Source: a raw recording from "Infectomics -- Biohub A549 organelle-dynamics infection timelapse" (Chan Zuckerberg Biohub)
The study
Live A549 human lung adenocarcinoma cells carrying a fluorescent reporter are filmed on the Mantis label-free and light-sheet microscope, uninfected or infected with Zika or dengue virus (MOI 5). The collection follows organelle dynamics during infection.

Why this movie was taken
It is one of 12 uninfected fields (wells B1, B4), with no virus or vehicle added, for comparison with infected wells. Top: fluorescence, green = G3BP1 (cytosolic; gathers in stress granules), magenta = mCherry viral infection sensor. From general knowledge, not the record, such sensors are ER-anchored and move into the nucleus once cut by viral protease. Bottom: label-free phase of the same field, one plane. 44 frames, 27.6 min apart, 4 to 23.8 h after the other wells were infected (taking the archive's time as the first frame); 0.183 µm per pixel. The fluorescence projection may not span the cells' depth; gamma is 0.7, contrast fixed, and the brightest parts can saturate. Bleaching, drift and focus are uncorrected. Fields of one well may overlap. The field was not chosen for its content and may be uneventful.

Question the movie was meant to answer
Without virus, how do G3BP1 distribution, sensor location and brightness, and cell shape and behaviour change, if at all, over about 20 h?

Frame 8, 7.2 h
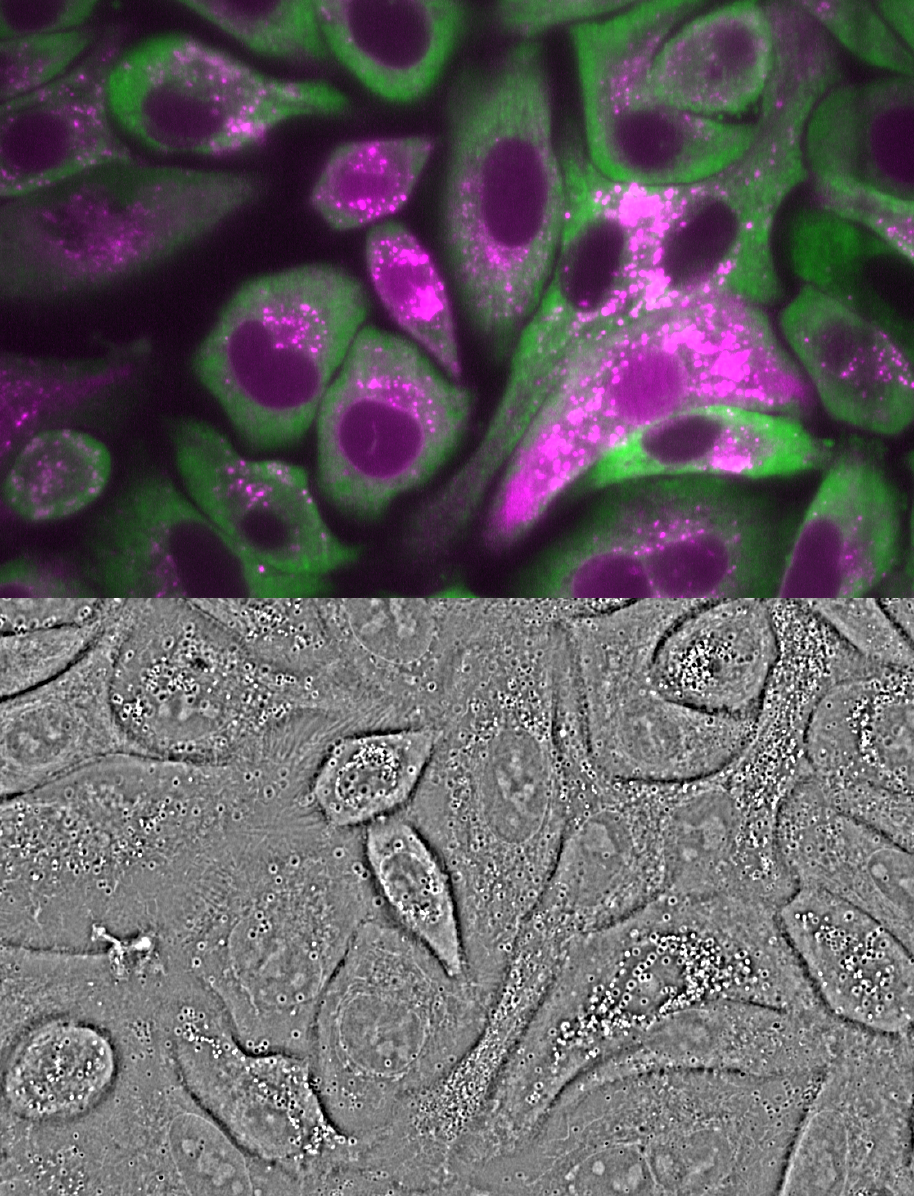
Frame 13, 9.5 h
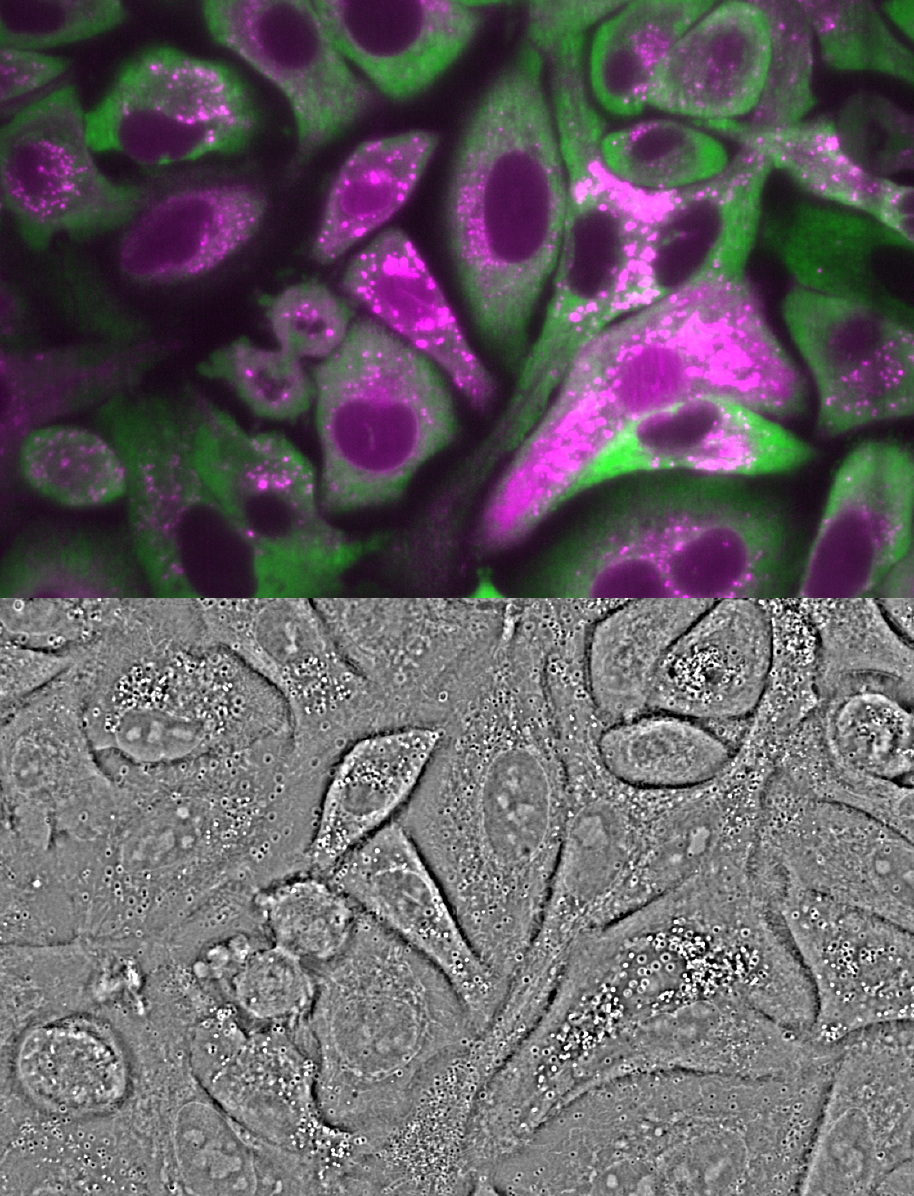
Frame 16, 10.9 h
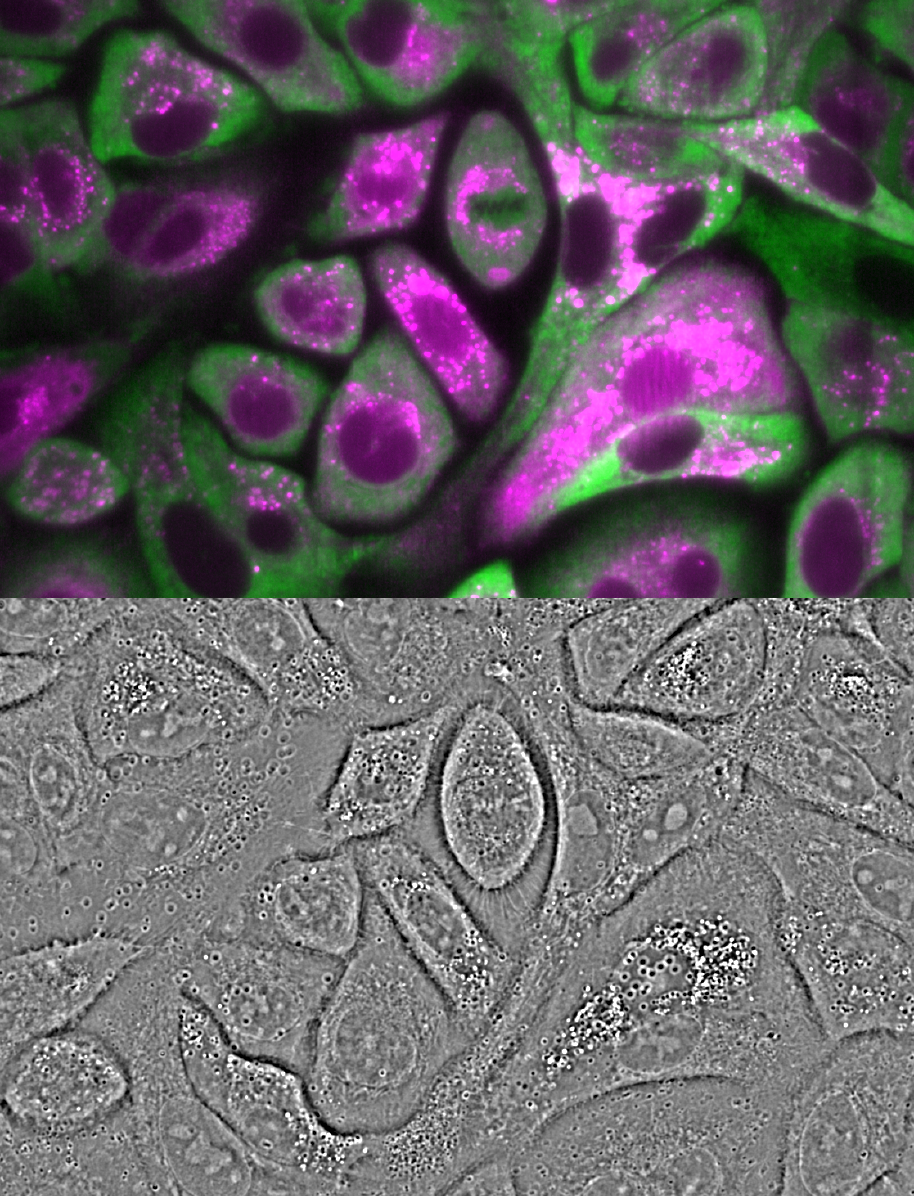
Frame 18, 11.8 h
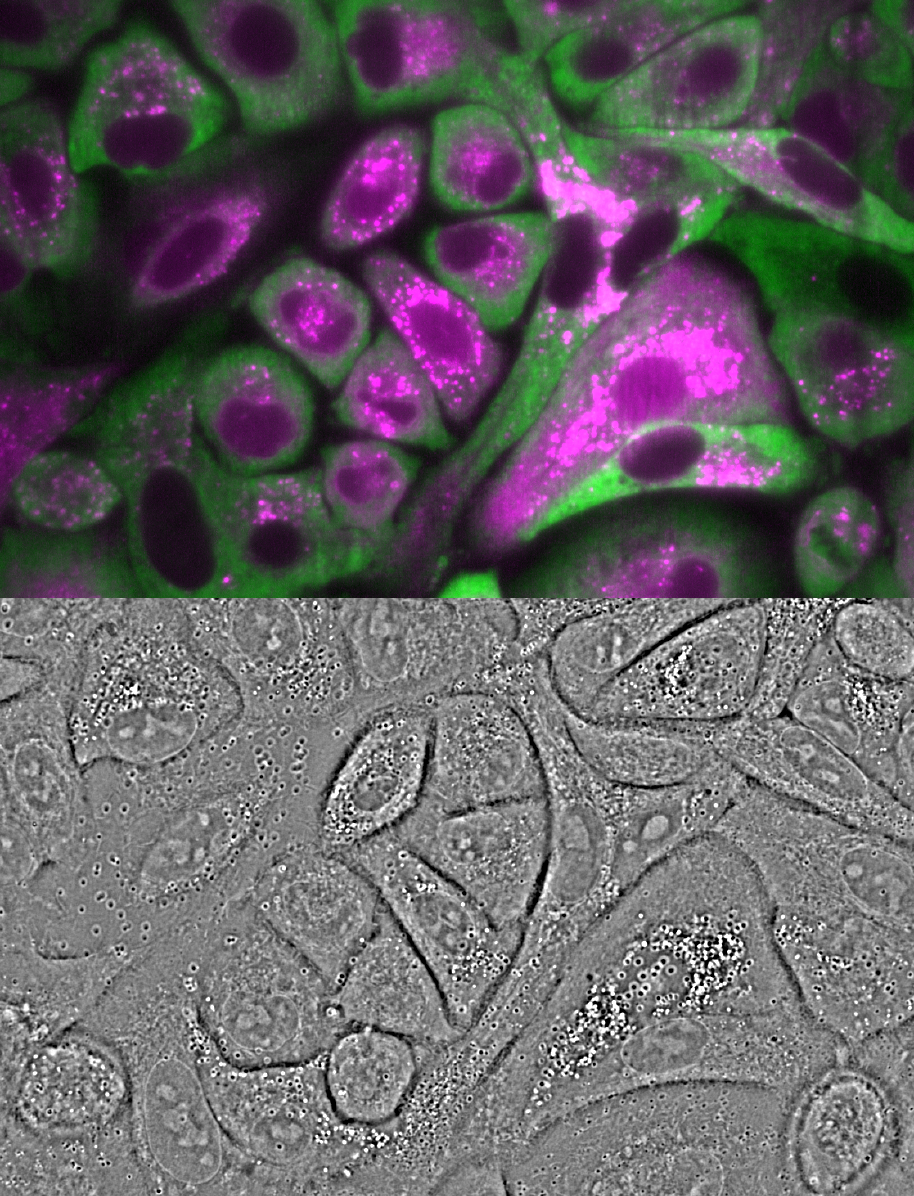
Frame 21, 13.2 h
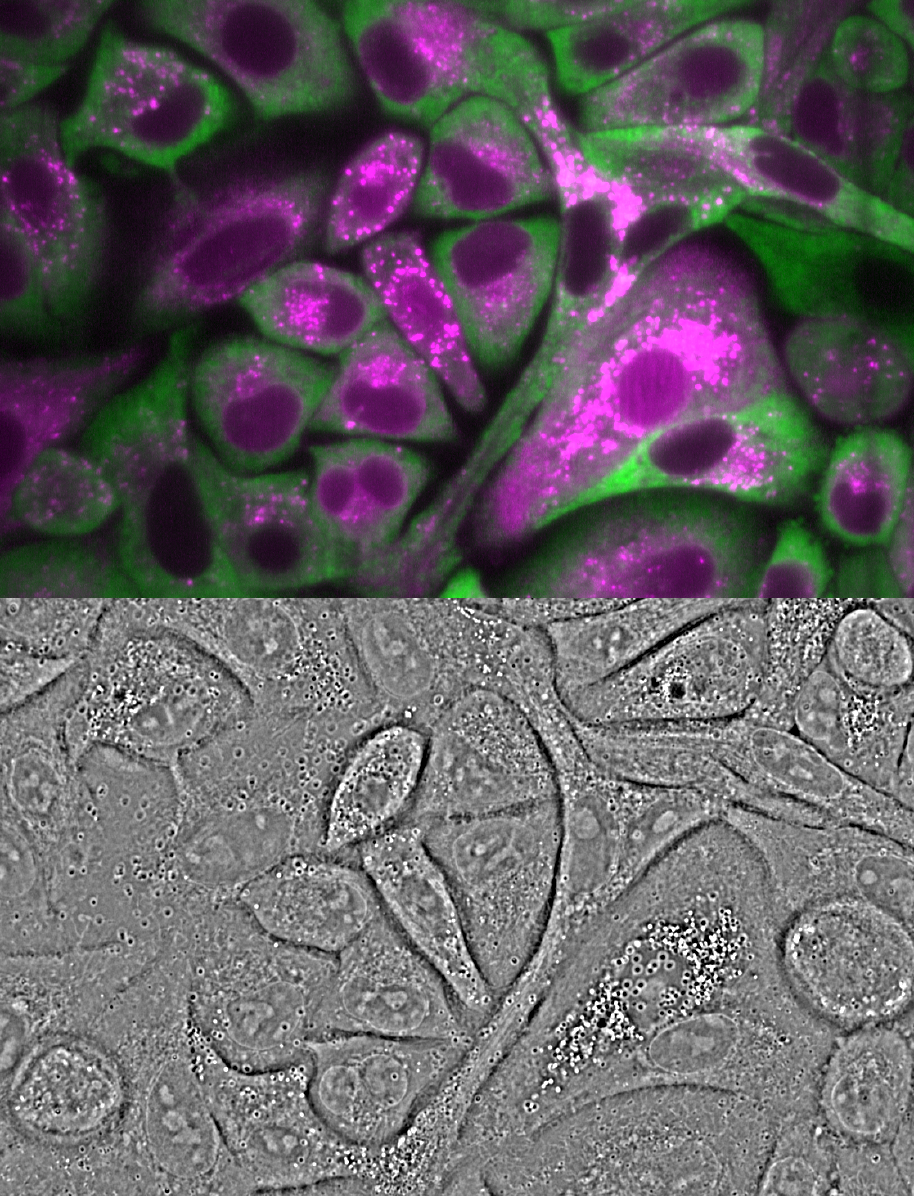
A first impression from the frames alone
The most puncta-loaded cells do not divide, while most dividing cells carry few puncta. About ten divisions occur after 5.8 h, mostly in cells with sparse sensor puncta. None of the heavily loaded cells named here is seen to divide after that time. The first spindle-shaped mother was puncta-bearing and did divide, and a moderately loaded cell right of the crescent divides at 13.7 h, so load is not an absolute block. Division halves the organelle load, so slow cycling could cause accumulation; alternatively, loaded or binucleate cells may be arrested, polyploid or senescent-like. In an infection assay this would make sensor background depend on cycling state.

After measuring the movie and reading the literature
Cells full of sensor spots still divide
In this field the cells with the most red sensor spots did not divide, but in two other fields of the same uninfected well 9 of the 13 most heavily spotted cells did, so spot load does not generally tell which cells will divide.

Not tested, because no marker exists in these films: whether any cell is arrested, polyploid or senescent, and whether the red spots are lysosomes. All sensor-bearing fields opened come from one well.

The first reader noticed that the cells most crowded with red sensor spots did not divide over the following 18 hours. I followed 21 cells in this field from 5.8 h. None of the six named cells divides, five of them are the five most loaded, and one of the top seven divides against ten of the other fourteen (p=0.024). The second half of the claim is weaker: three of eleven dividing cells carry well above the median load. The spots belong to the sensor, since cells without it show essentially none.

The generalisation fails. In two further fields, 9 of 13 cells above a load of 300 divide, and 6 of 7 above 500, against 0 of 3 in the original field. Total load does not separate dividing from non-dividing cells there (AUC 0.42, p=0.38). Over all three fields, 12 of 22 loaded cells divide against 25 of 40 others. One cell packed with spots above its nucleus splits at frames 35-36 and its neighbour follows. As a general rule, load is neither a block nor a predictor.

Part of the original pattern has an ordinary reason. The sister pair had just been born, and I saw no second division in five other families within the time left. Another loaded cell is binucleate. Without the sisters and the two extreme cells, total load no longer differs (p=0.35). That is not the whole story: the field differs from the other two by slightly more than chance, and only just includes zero without the newborns.

Several measurements lean the reader's way. Pooled load per area is higher in non-dividing cells (p=0.04-0.05), as is the fraction of area in spots (p=0.017), and one of the other fields leans the same way. Against this, future dividers are larger (p=0.014), rounded cells look denser in a projection, and these differences vanish without the four cells just named (p=0.13-0.30). A weak effect is not excluded.

Two cells with over twice the load of any other never divide. More lysosomal content in arrested cells is established (PMC10152146) and mCherry survives in lysosomes (PMC3931630), so even this would be a familiar kind of result, and two cells cannot carry it. Outlines and fates came from one unblinded observer. The counts in this field stand; the proposed link between sensor background and cycling state is not supported.

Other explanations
1. Extreme load marks a non-cycling or polyploid state, roughly 15%. For: M9 (binucleate) and M10 carry more than twice the load of any other of the 62 cells and neither divides (0 of 2). Against: two cells only; binucleate B7 and B10 have low loads and giant A6 is low per area; no arrest marker.
2. A weak real effect of load per area, roughly 15%, overlapping with 1. For and against: as under (a) to (c) above; confounded by cell size and rounding.
3. Dilution: slow cycling causes accumulation. Untested. Puncta-free M20 and A13 do not divide, which argues against load simply tracking time since division, but they may not express the sensor. Family load through one mitosis (B18: 726 before, 1071-1251 after) is distorted by rounding and decides nothing.
4. Load blocks division. Contradicted as a general rule: 6 of 7 cells above 500 in the other fields divide.
5. Autofluorescence or lipofuscin: not the main source (well B1; one field measured).
6. G3BP1 bleed-through: unlikely; green M20 and A13 show no puncta.
7. Edge losses: interior-only cells give the same split (main AUC 0.83, p=0.05; others 0.47, p=0.84).
8. Fate errors: without M2 and M3, or scoring B5 either way, the conclusions hold.

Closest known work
Nearest opened: PMC10152146 (passages). Lysosomal content rises about 3-fold in senescent compared with proliferating fibroblasts, with TFEB/TFE3 required. Same: more lysosomal material in non-dividing cells. Differs: induced senescence, population measures, no division tracking, no ER sensor. Since the relation does not replicate here, nothing is left as new beyond two unexplained cells.
PMC3931630 (opened; passages): mCherry can be cleaved from fusions inside lysosomes and keeps fluorescing there; it cites work that GFP-like proteins accumulate in lysosomes. Same: a plausible origin of sensor puncta. Differs: lysosomal fusions; nothing on division in the passages read.
PMC9640912 (opened; passages): ER-anchored dengue-protease reporter, mock cells filmed 20 h. Differs: no passage read concerns puncta or cell cycle.
Not opened, abstract only: PMC6884460 (enlarged lysosomes in quiescent neural stem cells), PMC8836802 (unequal lysosome inheritance), PMC9101266 (dormant polyploid giant cells in lung cancer lines).

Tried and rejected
Edge matching on phase images failed its positive control (0.11-0.15) and was discarded; on smoothed green images, same-field controls gave 0.45-0.95 and between-field matches at most 0.59, so no sign of overlap, with some weak controls.
Load against time of division among dividers: rho -0.12, p=0.50. Field-stratified permutation: total p=0.77, per area p=0.10.
Family load through mitosis: not interpretable.
First draft called this an artefact; changed to 'not real', because the counts in this field are correct and it is the generalisation that fails. First draft also attributed the main-field pattern chiefly to newborn and unusual cells; a check shows that this is only part of it.
A dilution/lipofuscin search was refused, no searches left.

